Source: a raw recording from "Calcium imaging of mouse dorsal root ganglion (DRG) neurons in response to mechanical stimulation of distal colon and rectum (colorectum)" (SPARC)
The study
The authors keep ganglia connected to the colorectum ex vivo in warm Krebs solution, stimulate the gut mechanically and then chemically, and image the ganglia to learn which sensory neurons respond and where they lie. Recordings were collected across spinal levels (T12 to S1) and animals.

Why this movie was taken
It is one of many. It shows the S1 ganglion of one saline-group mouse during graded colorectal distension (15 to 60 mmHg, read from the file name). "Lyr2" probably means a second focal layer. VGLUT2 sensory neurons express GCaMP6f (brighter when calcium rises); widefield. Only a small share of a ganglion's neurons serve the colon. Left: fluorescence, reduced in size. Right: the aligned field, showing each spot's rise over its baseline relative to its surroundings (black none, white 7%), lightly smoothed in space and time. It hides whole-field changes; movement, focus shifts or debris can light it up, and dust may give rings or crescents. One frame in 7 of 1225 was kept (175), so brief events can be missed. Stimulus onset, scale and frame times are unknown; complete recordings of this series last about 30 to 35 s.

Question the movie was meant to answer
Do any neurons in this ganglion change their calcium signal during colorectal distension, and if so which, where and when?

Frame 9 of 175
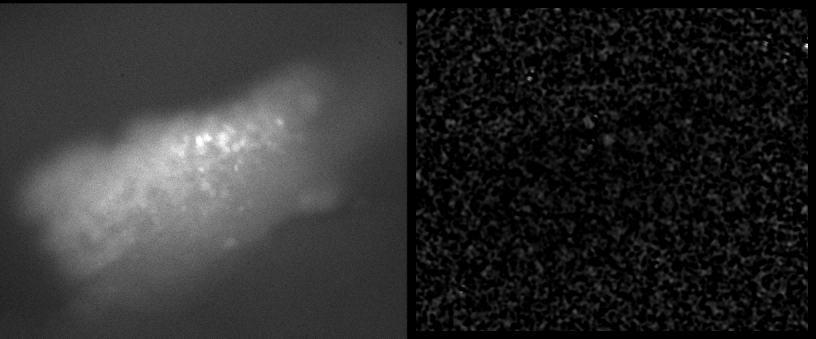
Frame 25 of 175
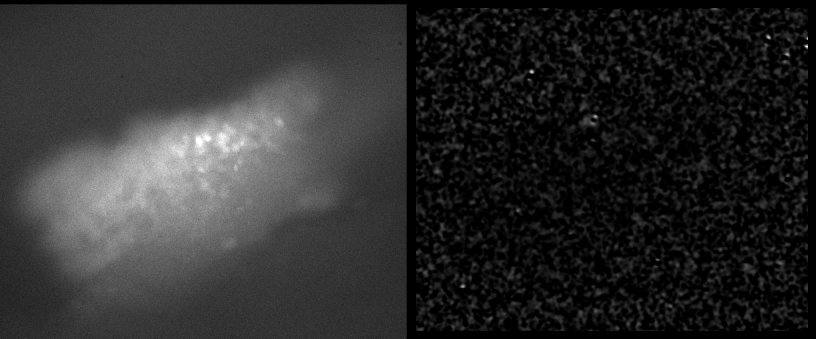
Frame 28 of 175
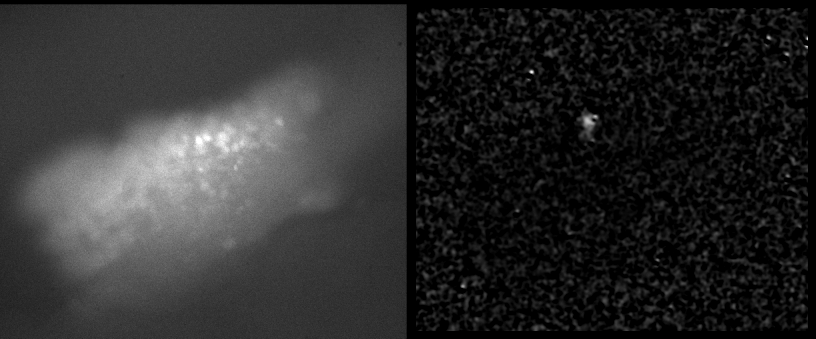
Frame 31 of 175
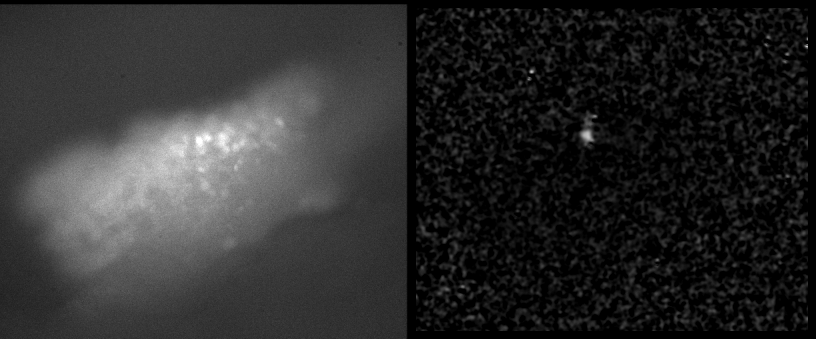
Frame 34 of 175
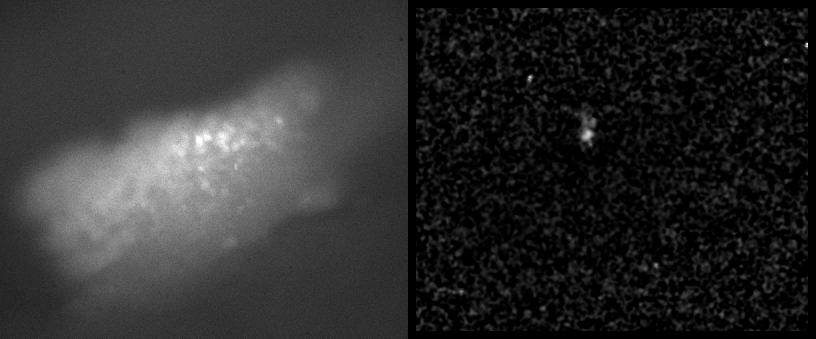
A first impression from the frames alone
One S1 neuron fires in all four presumed distension steps, without grading, and stops after the last release. Seen: soma-sized rises peak near frames 11, 17, 27, 48, 54, 78, 93, 113 and 125 during the holds, giving three, two, two and two per hold. There are none before the first slide and none from about 133 to the end. Larger ganglion displacement brings neither more nor clearly larger events. Inference: a low-threshold colorectal afferent that reports stretch but not its strength, or one that adapts between steps so that rising pressure is cancelled. It also fires between steps and the quiet baseline is only a few frames, so a spontaneously active cell that falls silent late remains possible.

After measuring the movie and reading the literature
One sacral neuron flashes irregularly during gut stretching
One sensory neuron in a mouse sacral ganglion gave about 12 calcium flashes while the gut was inflated in four steps, nine during steps and three in the short pauses, which is too few and too unlocked to show that it was reporting stretch.

What speaks against the reader's reading comes first. The neuron shows no preference for distension holds: 9 of 12 transients fall in them against 9.7 expected by chance (p 0.97). In the other run of the same ganglion it gives two clear transients, two marginal ones and none clear in step 4. The tests that would decide (a pressure trace, shuffled steps, a long unstimulated baseline, the full-rate frames) cannot be run here.

What is seen is sound. A soma-sized spot near the ganglion's long edge brightens abruptly by 4-7% and decays slowly. All nine of the reader's peaks stand 6-14 sd above 400 other ganglion sites, measured in the deposited fluorescence with the dusty side excluded and residual shift corrected. The derived right panel did not create them, and sampling one frame in seven can merge spikes but not invent such rises.

Ganglion displacement gives four holds of about 24 frames with 8-frame gaps, matching the paper's 5-s steps if the movie lasts about 35 s (inference). Counts per hold are 3, 2, 2, 2, as reported. Three more events occupy the first two gaps. With only 23 gap frames the gap-to-hold rate ratio is 1.43 with an interval of 0.25-5.75: strict step-by-step gating fails, but a weaker dependence survives. Neither size nor number rises with step, again with little power.

The late silence is real: none of 12 events in the last 46 frames (p about 0.01, noticed after the fact), and no late events in the repeat. Yet the last onset precedes the release and the preceding intervals were already long. The seven opening frames are slightly above the late level in both runs, so they are not a clean quiet baseline.

Activity independent of steps does occur: a neighbouring neuron in the repeat run fires at frames 167-173, long after distension ended, and in an L6 ganglion from another mouse 3 of 10 spots peak before the first inferred step.

I put ordinary ongoing firing with a late lull at about 50%, and a low-threshold stretch afferent carried across the brief releases at about 42%. Cause is untested in either case. Both are familiar. PMC7991386 already has a class that responds at all four pressures; mouse rectal afferent endings discharge steadily when stretched (PMC3791392); human rectal nerves fire irregularly with long pauses (PMC5298880). The claim covers one neuron in one ganglion of one mouse, and nothing wider.

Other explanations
1. Low-threshold colorectal stretch afferent, weakly graded or saturated, carried across the roughly 1.6-s gaps by residual tone or after-discharge: about 42%. For: all 12 events lie in frames 8-129 (chance about 0.013 if uniform, post hoc), 4 of 4 holds have events, late silence in both runs. Against: no hold preference, 6-7 frame latencies at steps 2 and 4, silent third gap, no clear step 4 response in the repeat.
2. Adapting afferent in which rising pressure is cancelled: a sub-case of 1, not separable because pressure and time are confounded. Late intervals lengthen (15, 20, 11 frames), equally expected from rundown.
3. Flow-sensitive unit, or nerve pulled by ganglion movement: about 6%. Most events are mid-hold, not at slides.
4. Movement, focus, dust or processing artefact: about 2%. Right-panel filtering and smoothing cannot be the source, since the events are in the left-panel fluorescence; control sites do not show them. Keeping 1 frame in 7 (about 0.2 s) cannot create soma-shaped rises lasting several frames, but can merge spikes and so hide grading in spike number.
Lyr1 and Lyr2 are probably separate trials: dust at the same sensor positions and different event times. Inference, not recorded.

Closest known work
Nearest: PMC7991386 (opened). Same: preparation, 5-s steps, low-threshold class responding at 15-60 mmHg. Differs: distension-evoked spikes described as generally above 2 Hz and not resolvable singly, whereas these transients are separate and not step-locked.
PMC6513768 (opened, passages): 791 colorectal afferents, 8.3% in S1, same classes.
PMC3791392 (opened, passages): mouse colon rectal afferent endings show no transients when slack and a maintained discharge under maintained stretch; endings, not somata.
PMC5298880 (opened, passages): human rectal nerves with irregular spontaneous firing and pauses up to 30 s; multi-unit electrical recording.
Left as new: only this one neuron's event list, no new principle.

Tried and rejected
Whole-field phase correlation to recover movement: the left panel is already aligned, so border and dust were used. Dust or misregistration as source: rejected. Bleed from the neighbouring neuron as source of the frame 34-37 event: not supported, but the event was also left out as a check. Statement that gaps have as high a rate as holds: withdrawn as too strong, because the interval is 0.25-5.75. Small Lyr1 bumps in step 4: rejected, inside control-site range. L6 20200617: dropped as unscored; its plot was not displayed and its map shows many edge-like responses. Side-by-side layout assumed at first for four movies; corrected.

